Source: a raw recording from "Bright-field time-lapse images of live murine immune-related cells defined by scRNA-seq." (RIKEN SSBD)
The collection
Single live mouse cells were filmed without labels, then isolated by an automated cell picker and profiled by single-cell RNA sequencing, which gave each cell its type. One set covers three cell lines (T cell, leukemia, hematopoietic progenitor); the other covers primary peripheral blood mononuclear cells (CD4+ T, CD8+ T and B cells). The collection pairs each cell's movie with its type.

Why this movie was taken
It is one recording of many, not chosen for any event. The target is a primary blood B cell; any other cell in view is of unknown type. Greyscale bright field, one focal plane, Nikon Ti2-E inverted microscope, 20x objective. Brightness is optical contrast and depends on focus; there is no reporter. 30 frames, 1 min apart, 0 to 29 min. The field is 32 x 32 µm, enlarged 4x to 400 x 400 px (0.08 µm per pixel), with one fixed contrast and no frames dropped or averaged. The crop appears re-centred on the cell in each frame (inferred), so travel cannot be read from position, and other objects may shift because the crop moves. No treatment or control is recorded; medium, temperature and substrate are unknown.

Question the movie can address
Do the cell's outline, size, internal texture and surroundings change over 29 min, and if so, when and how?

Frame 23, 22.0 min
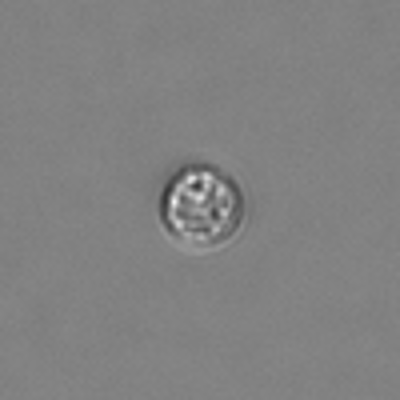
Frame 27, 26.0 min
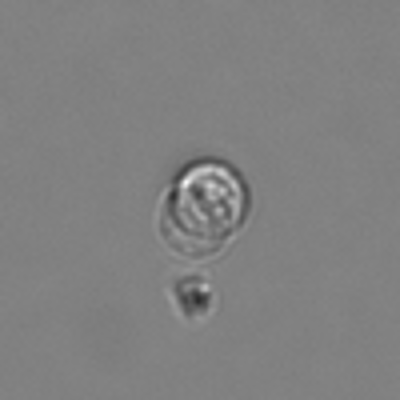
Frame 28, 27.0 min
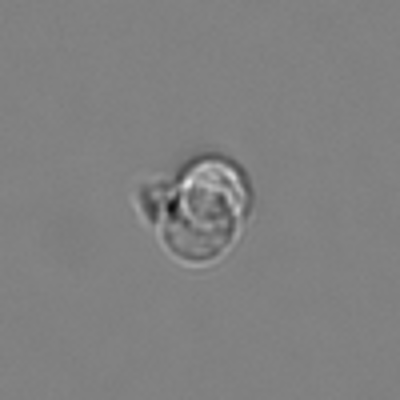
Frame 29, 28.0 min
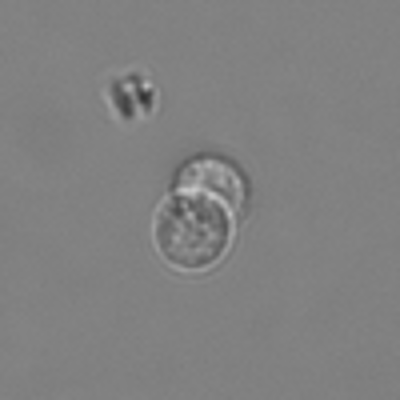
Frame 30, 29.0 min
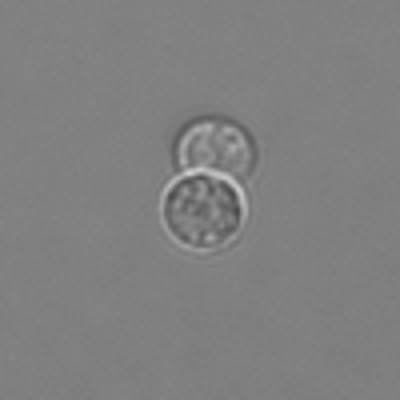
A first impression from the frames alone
The B cell may have passed over its companion, so the textured cell at the end may be the sequenced B cell. Seen: until 26 min the upstream cell is strongly mottled with a dark margin, and the downstream companion is pale. At 28-29 min the downstream cell has the stronger mottling and the final crop is centred on it, while the upstream cell is pale. My notes kept the identities by position and edge contrast. That requires the B cell to close on the companion along the drift direction (about 4.7, 3, then 2 µm between centres) and then fall back, while the two also exchange interior contrast. If the B cell slid over the companion between 26 and 27 min, relative motion of about 5 µm in that minute, the approach never reverses and each cell roughly keeps its own texture strength. The cost is that each must change its edge contrast, as a height exchange could do. Both readings remain open. The choice decides which cell the transcriptome describes, and whether the pair shows weak sticking or simple overtaking.

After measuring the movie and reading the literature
The two overlapping cells probably did not swap
In one movie a B cell and a pale neighbour overlap and then part; the measurements favour each staying on its own side, so the textured cell centred in the last frame is probably the neighbour, but images a minute apart cannot prove it and the B cell fades in a way we cannot explain.

This report concerns one encounter in one movie. The decisive tests, raw frames, tracks, a picker image or faster sampling, could not be run, and none of five other movies opened shows an overlap.

A primary mouse B cell and a pale neighbour overlap in the last six frames. The first reader suggested that the B cell passed over the neighbour between 26 and 27 min, so that the mottled cell centred at the end is the sequenced cell.

The encounter is real. The centres are 4.43, 2.99, 2.09, 2.96, 3.34 and 4.00 µm apart, and the method recovered 120 of 120 synthetic overlaps within 0.23 µm. The upper cell has a dark margin and the lower a bright one in six of six frames.

The interior texture is not exchanged; it converges. Both cells end near 8, weaker than the B cell in 22 of 22 solo frames, so the last frame identifies neither. Just after the proposed pass the lower cell measures only 5.6, weaker than all 22 solo frames, and the upper 13.9, just inside the range. The direction holds in 11 of 11 mask settings. Had the B cell become the lower cell then, its texture would have fallen to 0.42 in a minute, further than any of 20 controls. The pass would also need a 5.05 µm step between steps of 1.16 and 0.38.

Several measurements weaken this. The upper cell fades to 0.59 in the next two minutes, which none of 18 controls does; no reading explains it. Debris moves past at 7.6 to 9.2 µm per minute, so a 5 µm step is possible. The margin is a poor identity mark: the lone B cell changed sign in 5 of 19 one-minute pairs, and cells in other movies in 35 of 145. A pass needs both margins to invert in opposite directions together, which a common focus shift cannot give, but that argument is inference. A constant pair axis fits either reading.

I put no swap at about 82%, this pass at 13% and a swap at another time at 5%. The projection into one plane makes the overlap and hides height; sampling once a minute leaves the gap; the re-centred crop moves from the pair's midpoint to the lower cell, and says nothing secure about identity. Adhesion and the cause of fading are untested.

If the picker followed the final track, the transcriptome could belong to the neighbour; the record cannot say. Identity swaps in lymphocyte movies are a known hazard (PMC11809811). What is left as new is a caution about one track.

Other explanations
1. Pass or fast half-turn between 26 and 27 min (frames 27-28), about 13%. For: the approach need not reverse; a 5 µm step is available given the debris speed; B-cell margins can invert within a minute; crop ends on the lower cell. Against: 5.05 µm in one minute between steps of 1.16 and 0.38 (change-of-step RMS 3.28 against 1.32 µm); B texture ratio 0.42 (0 of 20 controls) while the companion's doubles (6.9 to 13.9); both margins invert in opposite directions at once, which a common focus shift cannot do (inference). Thus the proposed advantage, each cell keeping its texture, is not met.
2. Swap in another interval, about 5%: 5.03 µm (25-26 min), 6.3 µm (27-28 min), 7.3 µm (28-29 min). The last is as good on texture as no swap (summed log change 0.93 and 1.57 against 0.92 and 1.55) but needs the largest jump.
3. Measurement or display artefact: not a likely cause of the separations (120 of 120 synthetic overlaps within 0.23 µm). The single-plane projection does create the overlap and hides height order; one-minute sampling creates the identity gap; re-cropping removes true travel and changes centre. There is no averaging or dropped frame by the record. Focus or tilt may have produced the texture convergence; it cannot be separated from a biological change here.
4. Sticking against coincidental overlap: cannot tell. Non-overlapping rigid 5.8 µm spheres would need 3.7-5.4 µm height difference (geometry), whether or not they touch.

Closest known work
Nearest: PMC11809811 (opened in passages), DeepKymoTracker: states that a single identity swap in lymphocyte time-lapse can affect inference. Same: the hazard. Different: lineage tracking, no transcriptome. Left as new: only that one track in this dataset contains an ambiguous encounter.
PMC11081631 (opened in passages): ALPS picking of imaged human retinal pigment cells followed by RNA-seq. Same: image-to-transcriptome link. Different: cell type, and the passages read do not address overlapping tracks; that ALPS made the present data is inference.
PMC6065389 (opened in passages): bright-field contour and interior intensities vary with z. Same: optical basis. Different: yeast, bacteria, epithelial cells; no identity test.
PMC10371227 (not opened; abstract): resolves overlapping budding yeast. PMC13622468 (not opened; abstract): separates physical immune-cell doublets from coincidental transits by imaging cytometry.

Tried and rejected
Whole-ring radial-profile fits hit search limits; replaced by exposed-arc fits. Fixed background pattern as position marker: correlations about 0. Cell radius: solo ranges 39.1-42.7 px bright, 34.9-38.8 dark on arcs; pair 38.0-42.6 and 37.0-41.5: not decisive, and the frame 30 upper radius (41.5) exceeds the solo dark range, which counts mildly against upper = B. Ring contrast inside the overlap changes sign from frame to frame, cannot order the cells. Debris speed: undecided. Margin-sign continuity and axis constancy, used as strong evidence in my first draft, were downgraded after the flip counts and because a straight pass keeps the axis.

